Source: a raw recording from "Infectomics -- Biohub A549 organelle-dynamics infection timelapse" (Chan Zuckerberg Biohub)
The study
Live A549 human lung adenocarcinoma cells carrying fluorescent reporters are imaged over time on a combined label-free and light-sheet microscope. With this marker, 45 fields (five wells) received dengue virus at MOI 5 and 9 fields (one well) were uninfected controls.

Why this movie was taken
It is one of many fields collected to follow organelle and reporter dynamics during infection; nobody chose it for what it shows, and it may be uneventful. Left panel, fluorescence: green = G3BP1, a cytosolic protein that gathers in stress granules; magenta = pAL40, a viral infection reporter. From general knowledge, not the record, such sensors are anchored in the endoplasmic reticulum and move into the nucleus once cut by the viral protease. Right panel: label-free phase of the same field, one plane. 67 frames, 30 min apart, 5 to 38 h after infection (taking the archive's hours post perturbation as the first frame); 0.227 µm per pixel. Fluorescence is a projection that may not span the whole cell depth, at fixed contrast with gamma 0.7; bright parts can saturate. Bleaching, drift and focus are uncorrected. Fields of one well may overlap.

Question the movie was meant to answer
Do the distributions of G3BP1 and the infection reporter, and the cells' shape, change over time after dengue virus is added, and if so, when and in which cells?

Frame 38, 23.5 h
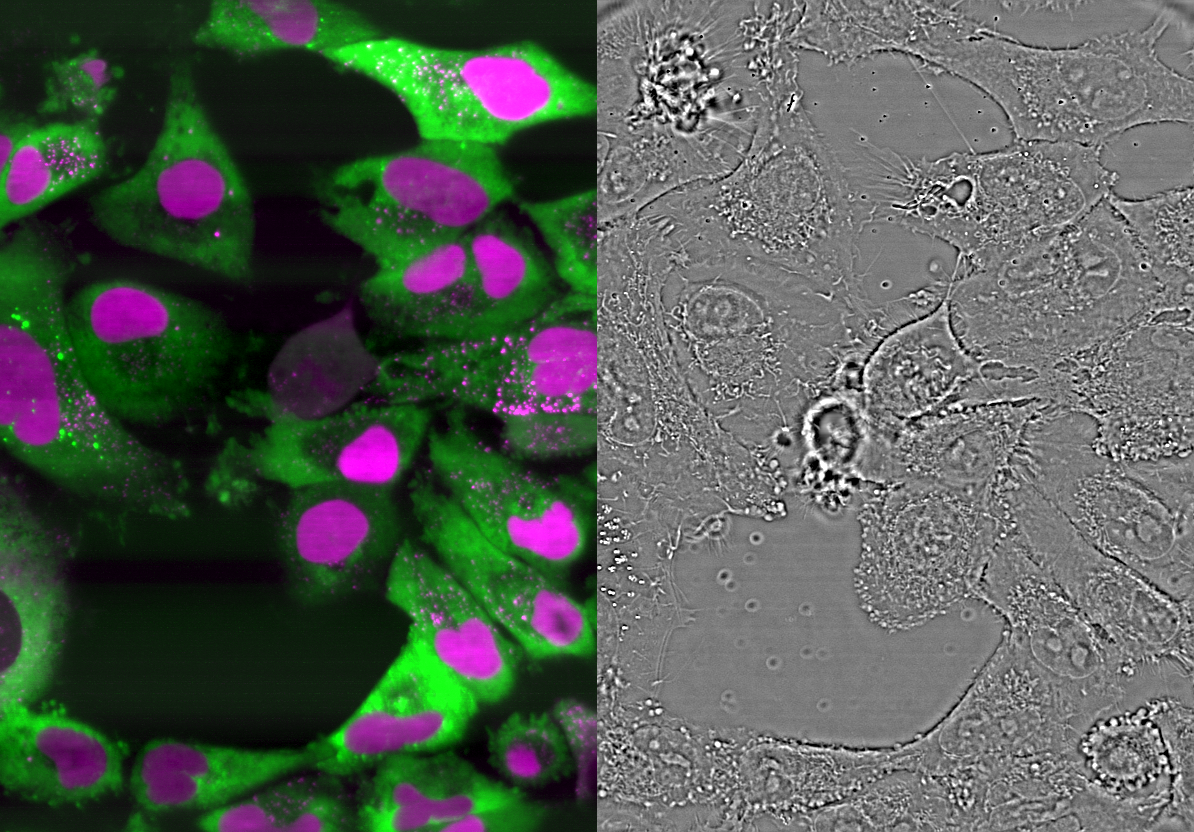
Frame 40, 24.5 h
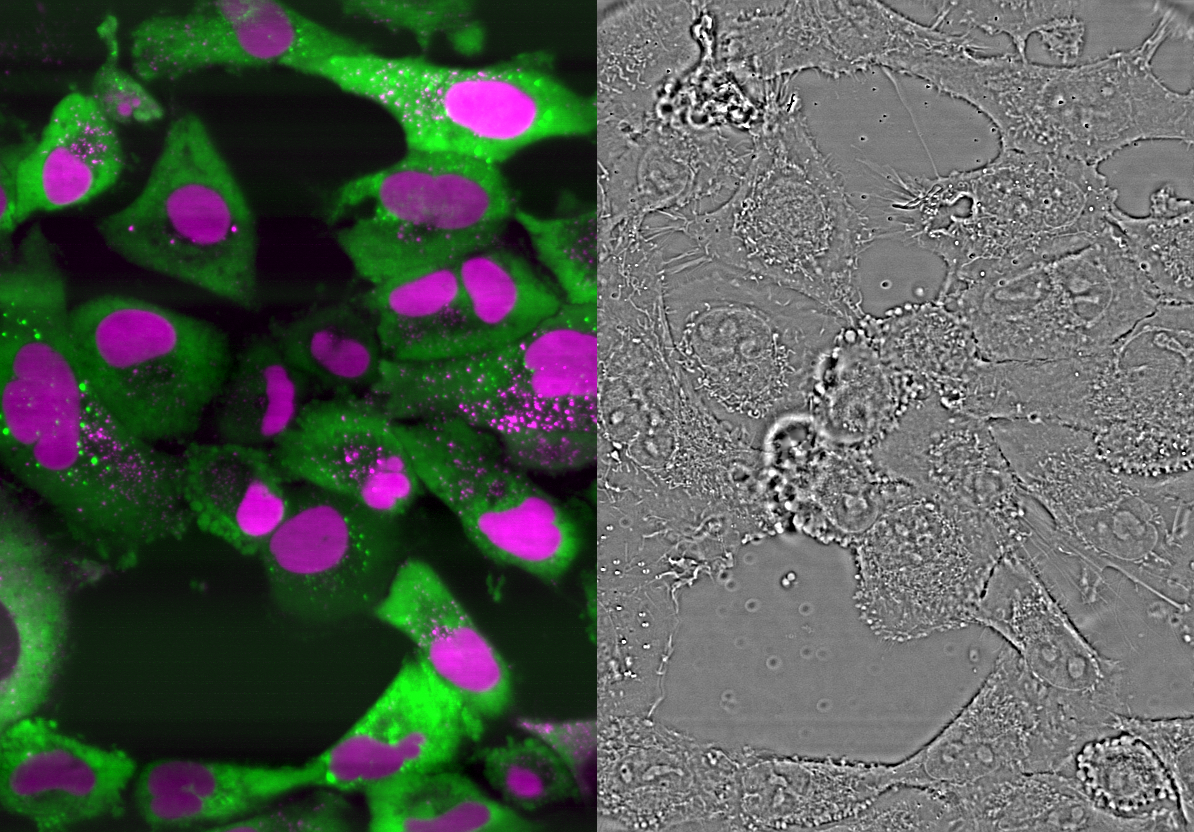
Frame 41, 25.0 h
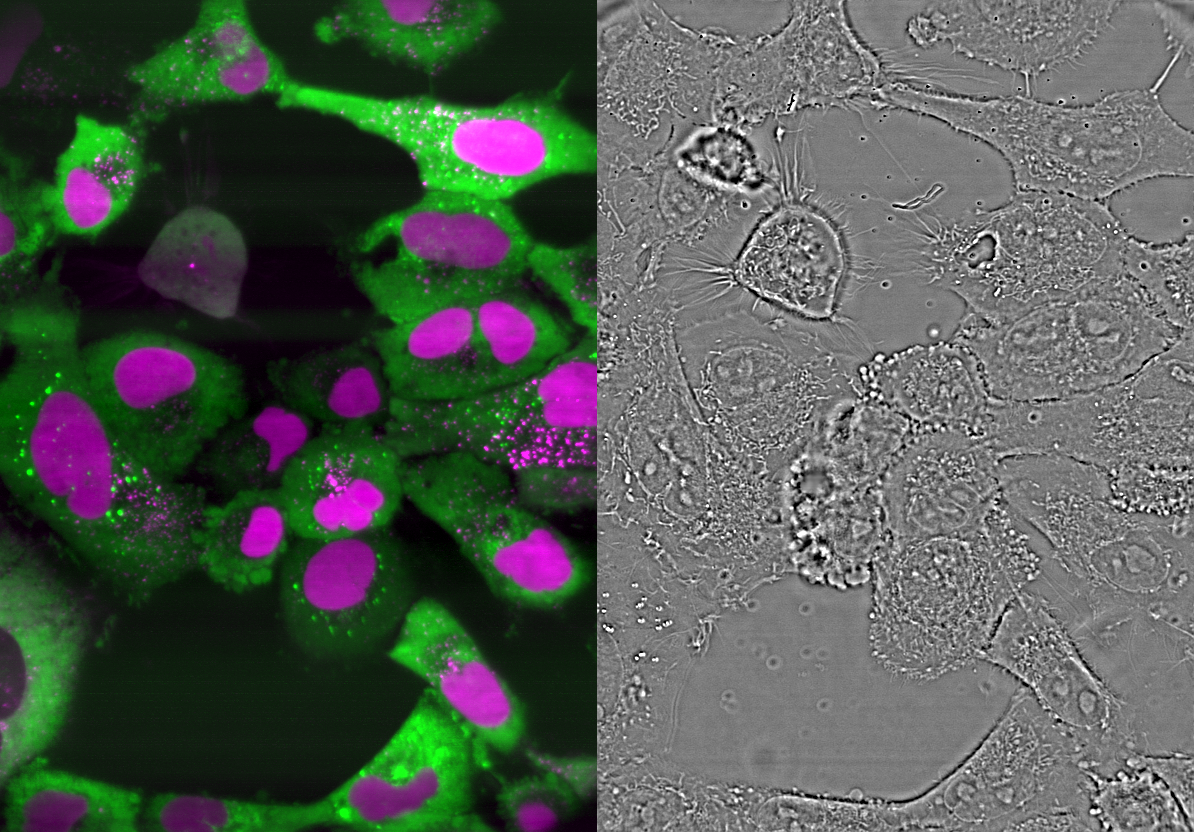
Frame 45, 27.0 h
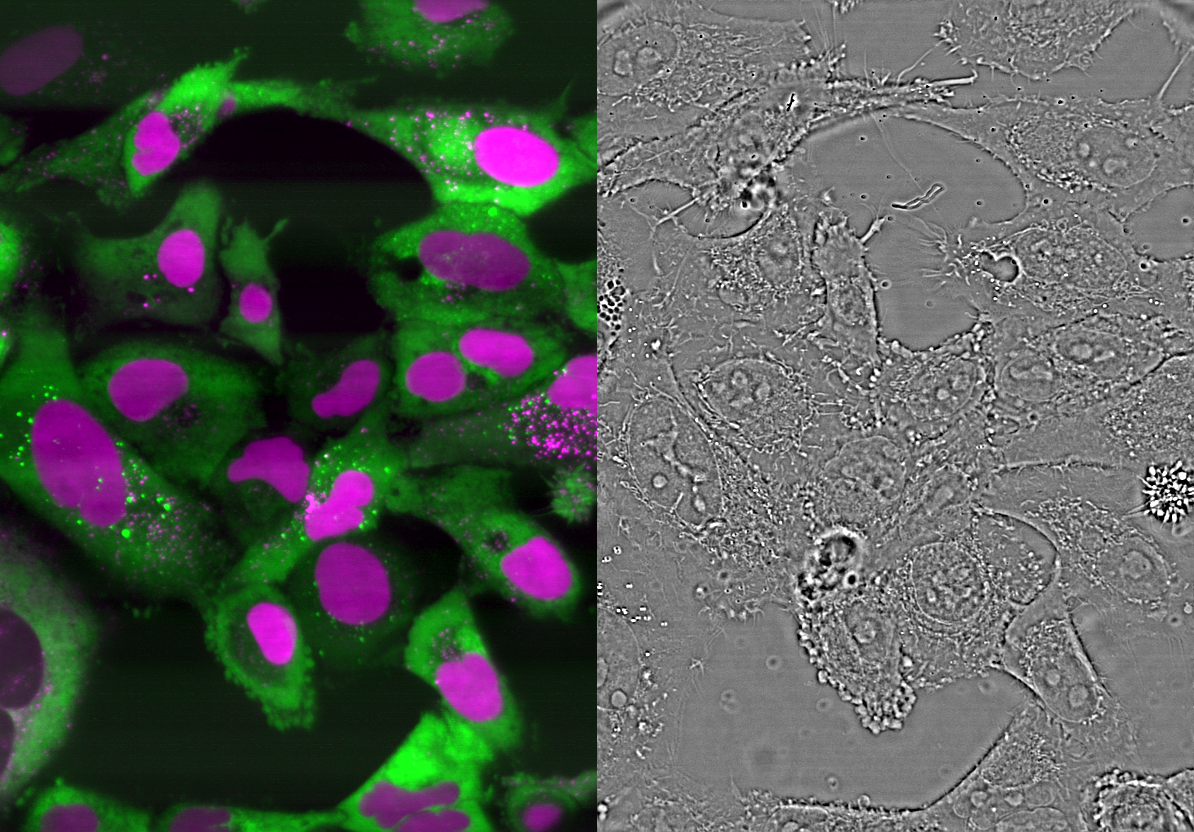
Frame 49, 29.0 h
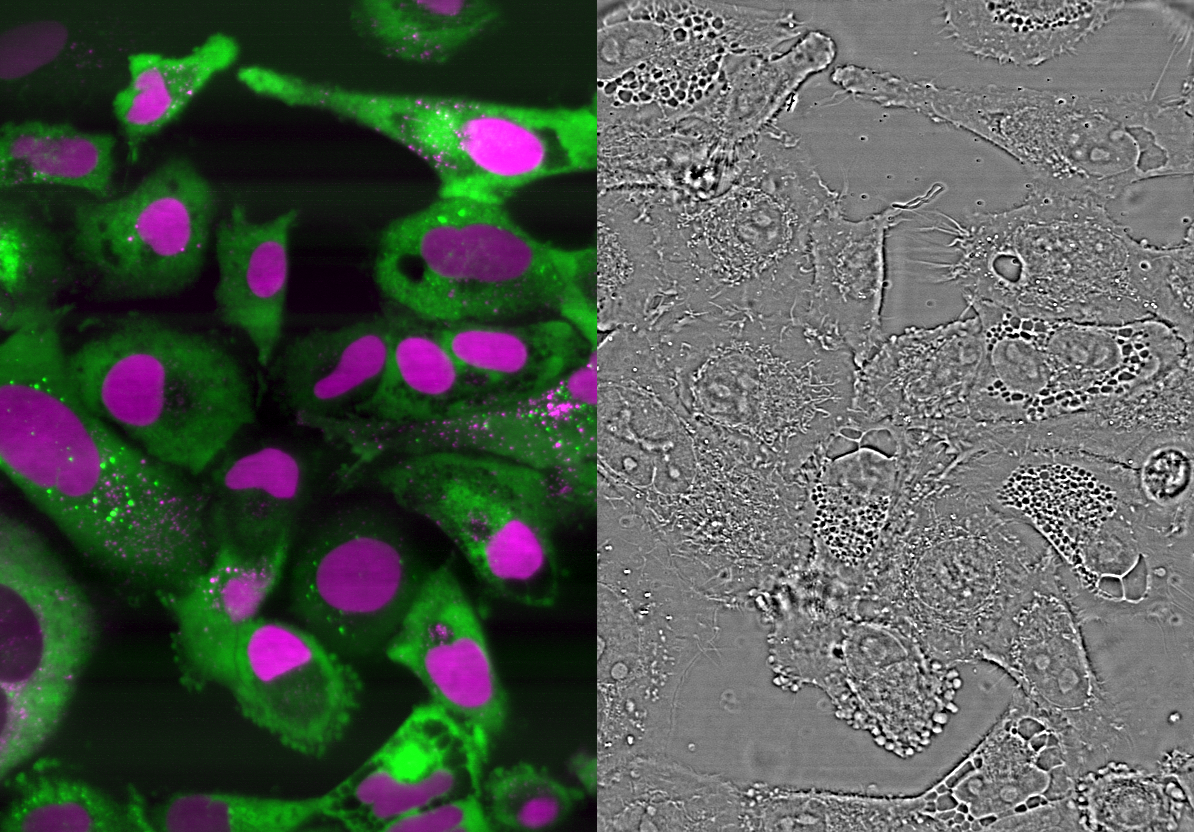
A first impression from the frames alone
A binucleate cell delays nuclear pAL40 entry by about 20 h, then both nuclei fill together. Seen: both nuclei stay dark under a pAL40 haze while nearly all neighbours are positive from about 11.5 h. From about 31 h to 35.5 h both nuclei fill at a similar pace, and they keep their outlines in every frame, so mitotic mixing does not explain it. Inference: this may be secondary infection by progeny virus, since release about a day after the first round is plausible. It may instead be a slow primary infection in a large cell, or a long block to protease production. The shared timing points to a cytoplasmic trigger, not independent leakage of each envelope. The delayed cell is a within-field comparison for its early neighbours.

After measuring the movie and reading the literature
A large two-nucleus cell shows infection signal late
In a dish where most cells signalled dengue protease activity by about 14 hours, one large cell with two nuclei did so only at about 29 to 35 hours, with both nuclei filling together; why it was late cannot be told from the movie.

No test that could name the cause (entry block, viral stain, z-stack) exists in these files. What follows establishes a timing, in one cell.

The reporter is thought to sit in the endoplasmic reticulum until dengue's protease frees it to enter the nucleus (general-knowledge note). Here most nuclei turn positive between about 8 and 14 h. One large cell on the left edge does not. Its cytoplasmic haze persists from the first frame, and its first nucleus is dark when it comes into view. Nuclear darkness before that is inferred.

Its upper nucleus stays at 0.09-0.11 until 28.5 h, turns upward near 29 h, passes half its rise by 33.5 h and levels near 0.54 at 36 h. The second stays within 0.04 of it until 34.5 h, after which frame-edge cropping makes it unreliable. From 30 h the cytoplasm dims from 0.11 to 0.02 while G3BP1 is flat, so the signal really moves; the projection cannot produce a nuclear rise from a fading cytoplasm. An earlier dimming, at 27-28.5 h, came with no nuclear rise and followed a fall in G3BP1, so it is probably spreading or focus. Both outlines are intact through the rise, so division does not explain it.

Paired filling is ordinary: 3 of 3 binucleate infected cells examined do it, the other two at about 10-15 h. Two nuclei therefore do not by themselves cause delay, and one cytoplasm with one protease pool explains the synchrony. Two of two binucleate uninfected cells measured were still dark at 37.5 h, which argues against spontaneous leakage.

Late cells are rare. Against roughly 86 bright nuclei in four infected fields (crude count), this is the only cell seen to fill after 29 h. One A3 cell apparently fills near 25-26 h; one A3 cell and two B3 sisters stay unconverted; B2 has no late cell.

Infection by progeny fits the clock: release from 16 h is reported in A549 cells, with later onsets at low dose attributed to secondary infection (PMC4697809). But the three unconverted cells and the lack of a second wave count against it. A slow, late or restrained primary infection fits at least as well. The rise itself is no slower than in three early cells, placing the delay before protease build-up, which both accounts allow.

A similar sensor has been timed in single cells, half-maximum near 14 h on average, in movies ending near 24 h (PMC9640912). This cell adds one later example: real, but of a known kind.

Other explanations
1. Focus, drift, bleaching or overlying cytoplasm: about 2%. For: an early parallel fall of both colours (frames 40-48). Against: in frames 51-67 nuclei rise more than fourfold with sharp edges while cytoplasm dims and G3BP1 is flat. The projection could mix cytoplasm into nuclear signal, but that would follow cytoplasm downwards, not rise.
2. Mitotic mixing: about 1%. Against: intact outlines during the rise.
3. Leakage or stress without infection: about 6%. For: no viral stain. Against: 0 of 2 measured uninfected binucleate cells, and none seen by eye in 2 control fields.
4. Binucleate state or large size causes the delay: about 5%. For: the late cell is both. Against: 2 of 2 other binucleate infected cells, including the large one in B3, fill at about 10-15 h; the delayed cells of A3 and B3 are mononucleate. Size was not measured across cells.
5. Independent envelope leakage: about 1%. Against: shared time course and sharp retention in both nuclei.

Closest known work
PMC4697809 (nearest; opened by passages): time-lapse of reporter DENV in A549 cells. First positives at 22 h, release from 16 h, later onsets (36-72 h) attributed to secondary infection at low MOI; onset varies between cells. Same: cell line, late-onset cells, secondary-infection reading. Differs: virus-encoded reporter, MOI 0.1-0.2, no paired nuclei in the passages read.
PMC9640912 (opened by passages): ER-anchored, protease-released NLS reporter in DENV-infected U2OS cells, MOI 10. Nuclear signal from about 8 h, half-maximum about 14 h on average, 23 cells timed singly. Same: sensor type and main wave. Differs: imaging ends near 24 h.
PMC8402812 (not opened; abstract): review of cell-to-cell variability of infection.
PMC7039541 (could not be opened): cited in PMC9640912 as a protease-activated reporter for single cells and plaques.
Left as new: one late example at MOI 5 with a translocation sensor, with both nuclei timed in one cell. No new mechanism.

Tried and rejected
An automatic count of bright nuclei also counts hazy whole cells (up to 11 objects at frame 1 or 10 in infected fields and up to 10 in controls), so it gives only the general trend and a rough denominator. A binucleate-specific delay was tested on binucleate cells in A3 and B3 and rejected. The second-wave survey was by eye in three other infected fields and this one; no onset-time distribution was made. Reading the whole cytoplasmic decline as transfer was rejected: its first part coincides with a G3BP1 fall and no nuclear rise. Searches for binucleation and delayed infection and paired nuclear import found no match.

